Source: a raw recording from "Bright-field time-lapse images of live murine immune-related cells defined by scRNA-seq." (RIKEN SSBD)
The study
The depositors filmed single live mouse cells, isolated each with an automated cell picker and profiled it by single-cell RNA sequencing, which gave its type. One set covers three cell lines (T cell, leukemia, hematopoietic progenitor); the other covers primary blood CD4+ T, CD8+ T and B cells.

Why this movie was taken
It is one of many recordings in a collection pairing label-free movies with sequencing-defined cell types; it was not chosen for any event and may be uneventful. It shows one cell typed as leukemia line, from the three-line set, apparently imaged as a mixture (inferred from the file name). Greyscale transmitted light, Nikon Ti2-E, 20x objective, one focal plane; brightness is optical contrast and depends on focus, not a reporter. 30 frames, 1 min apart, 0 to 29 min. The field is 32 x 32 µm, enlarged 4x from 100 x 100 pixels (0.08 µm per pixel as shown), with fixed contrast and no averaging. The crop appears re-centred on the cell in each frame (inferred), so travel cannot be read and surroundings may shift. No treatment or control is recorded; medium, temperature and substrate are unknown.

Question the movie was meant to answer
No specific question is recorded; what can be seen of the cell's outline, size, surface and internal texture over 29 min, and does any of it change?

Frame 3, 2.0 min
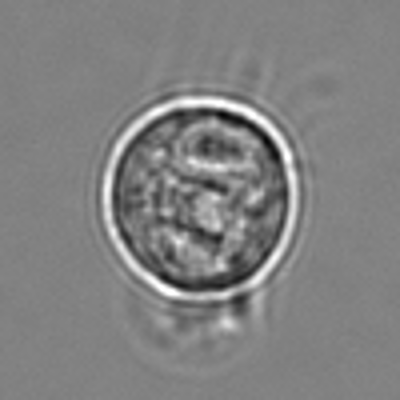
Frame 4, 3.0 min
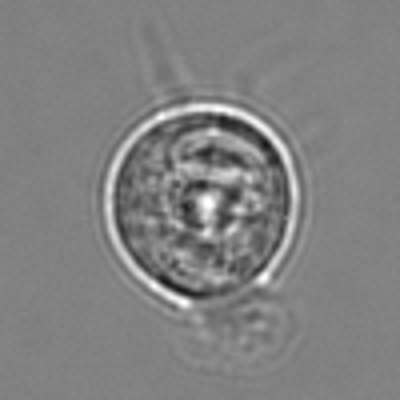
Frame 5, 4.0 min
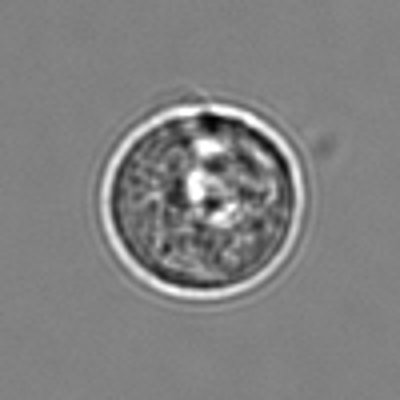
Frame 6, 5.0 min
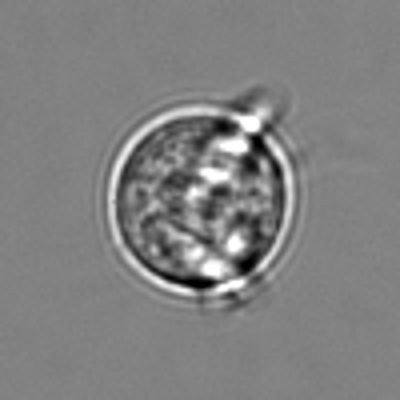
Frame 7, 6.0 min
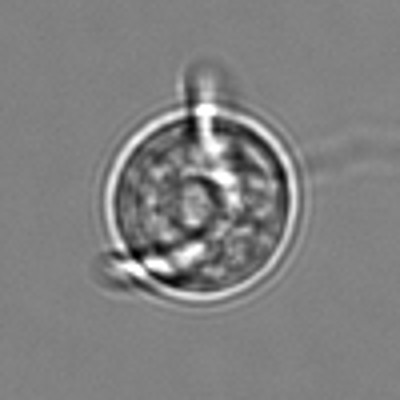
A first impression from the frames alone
Apparent side-switching could be a rotating membrane wave (circus movement) undersampled at 1 min. Seen: projections jump by tens of degrees to nearly opposite sides in one minute while the interior hardly turns. Some steps look like shifts around the rim: the projection at 2-3 min moves sideways, a skirt runs along the rim beside the fan at 12 min, and at 19-20 min a fading fan is followed by a finger about 50° farther round. Known: blebs or sheets can travel around rounded, poorly attached cells of other types. Inference: the notes favour independent, competing sites, but a wave circling in about a minute or less would give the same sampled jumps. The movie cannot separate these.

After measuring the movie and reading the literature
Jumping cell bulges: circling wave not shown
One round leukaemia cell put out sheets, fingers and bulges that often changed side between one-minute frames; a slow or regular circling wave does not fit, but a fast wave of uneven speed cannot be excluded.

What cannot be done comes first: telling a fast circling wave from separate outgrowths needs imaging every second or two, and this movie has one frame a minute. The answer is therefore a narrowing, from one cell.

The jumping is real. A nearly round leukaemia cell about 15 µm across shows protrusions above the bare first frame in 28 of 30 frames. The strongest moves at least 90° in 9 of 26 measurable steps, while the interior stays within 10° in 23 of 29 frame pairs.

A sampled wave of constant speed should make each frame repeat the last with a fixed shift. No shift beyond 40° stands out (p=0.997). Simulated waves made from this cell's own profiles, at half to three quarters of a turn a minute, were usually detected and never resembled the data unless very uneven. Slow or regular waves are therefore unlikely. Faster waves are a different matter: near one turn a minute they produce the same zero-shift peak that this cell has, and with 22% speed variation the test finds only 26%; at two turns a minute with 10% variation, 24%. My earlier wording that any steady wave was ruled out was too strong.

Other evidence leans towards separate sites. A thin filament stays near 20-30° in five of six frames (5-10), faint by eye in the sixth, while larger protrusions appear elsewhere. In frames 27-29 two separated sites coexist. At frame 21 a remnant stays at the old place beside the new finger. But site persistence is weak: 14 of 48 sites recur within 20°, where the median over all offsets is 10. Frames 2-4 show a real 18° sideways drift.

Could processing produce it? Frames are not averaged. Re-centring moves the whole crop and cannot create protrusions, though it shifts angles when a large bulge pulls the centre; rim fitting corrects most of this. A single focal plane hides activity above and below, so a wave passing over the top would be missed, and bare frames are not proof of absence.

Two other leukaemia movies of five opened also switch sides; a round progenitor does not; two could not be measured.

The record does not mention this. The nearest paper opened, PMC3305346, describes both waves in non-adherent amoebae and transient patches in round myosin-II-null ones. T-cell blebs that rise in 19 s and fall in 32 s make independent jumps plausible. Mechanism, adhesion and lifetimes are untested here.

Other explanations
A. Slow or regular circling wave (below one turn per min, or regular at 1.5 turns per min): against; about 3%. B. Fast circling wave, about one turn per min or more with uneven speed: not excluded by correlation; the published amoeba wave, 36 µm/min with SD 8, would be about 268°/min here with 22% variation, which the test detects in 76%; faster ones escape. The lasting filament and coexisting sites weigh against it but do not exclude it; about 12%. C. Brief partial waves redrawn every 3 min: power 21%; about 10%. D. Sideways drift of one protrusion by tens of degrees: seen at frames 2-4, compatible with the best explanation. E. Whole-cell rotation: against, interior still in 23 of 29 pairs. F. Crop re-centring or focus: see the full report. G. Preferred axis: second harmonic p=0.015, but p=0.068 when 3-frame persistence is kept; not established.

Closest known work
Nearest: PMC3305346 (passages opened). Non-adherent Dictyostelium carry curvature waves at 36±2 µm/min; non-adherent myosin-II-null cells are round with local transient protrusive patches not confined to one region and no travelling waves. Same: round cell with changing patches, and the wave/patch distinction. Differs: amoeba, mutant, 4 s imaging. PMC7028084 (passages opened): Arp3-depleted mouse T-cell blebs expand over 19 s and retract over 32 s; differs: at the leading edge, knockdown. PMC12148041 (passages opened): swimming fly fat cells form successive actin waves on the same side or in seemingly random places; differs: rearward contractile waves. PMC5010735 (passages opened): randomly oriented blebs in tumbling zebrafish progenitors. PMC9337749 and PMC4749172 (keyword passages only): no circus or rotating-wave hit. No paper on circus movement itself was found. What is left as new is only another cell line showing a known kind of activity.

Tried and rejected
First draft claimed a steady wave at any speed was ruled out; a check showed that this was too strong, and it is withdrawn. Coherence of main-site steps: R=0.30, p=0.12. Lag 2 and 3 maxima: not significant (p=0.25, 0.72; zero-shift at lag 2 p=0.0095). Arc skew as handedness: 14 positive, 10 negative, no consistent sign. First harmonic: p=0.94. Far-ring filament tracking gave 24, 24, 20, 14° in frames 5, 7, 8, 9 but picked other structures in 6 and 10 (60°, 0°). Masking the 0-42° sector left the zero-shift peak (0.175, p=0.0005), so the filament alone does not make it. The quiet progenitor gave a shifted peak (-128°, p=0.024; lag 2 -118°, p=0.029), set aside because its profile is under 2 µm and shifts do not grow with lag, but it shows that the mask test can give weak positives. In plate8_63 a front moves about 15°/min over frames 3-15 by eye, so slow travel is visible when present.

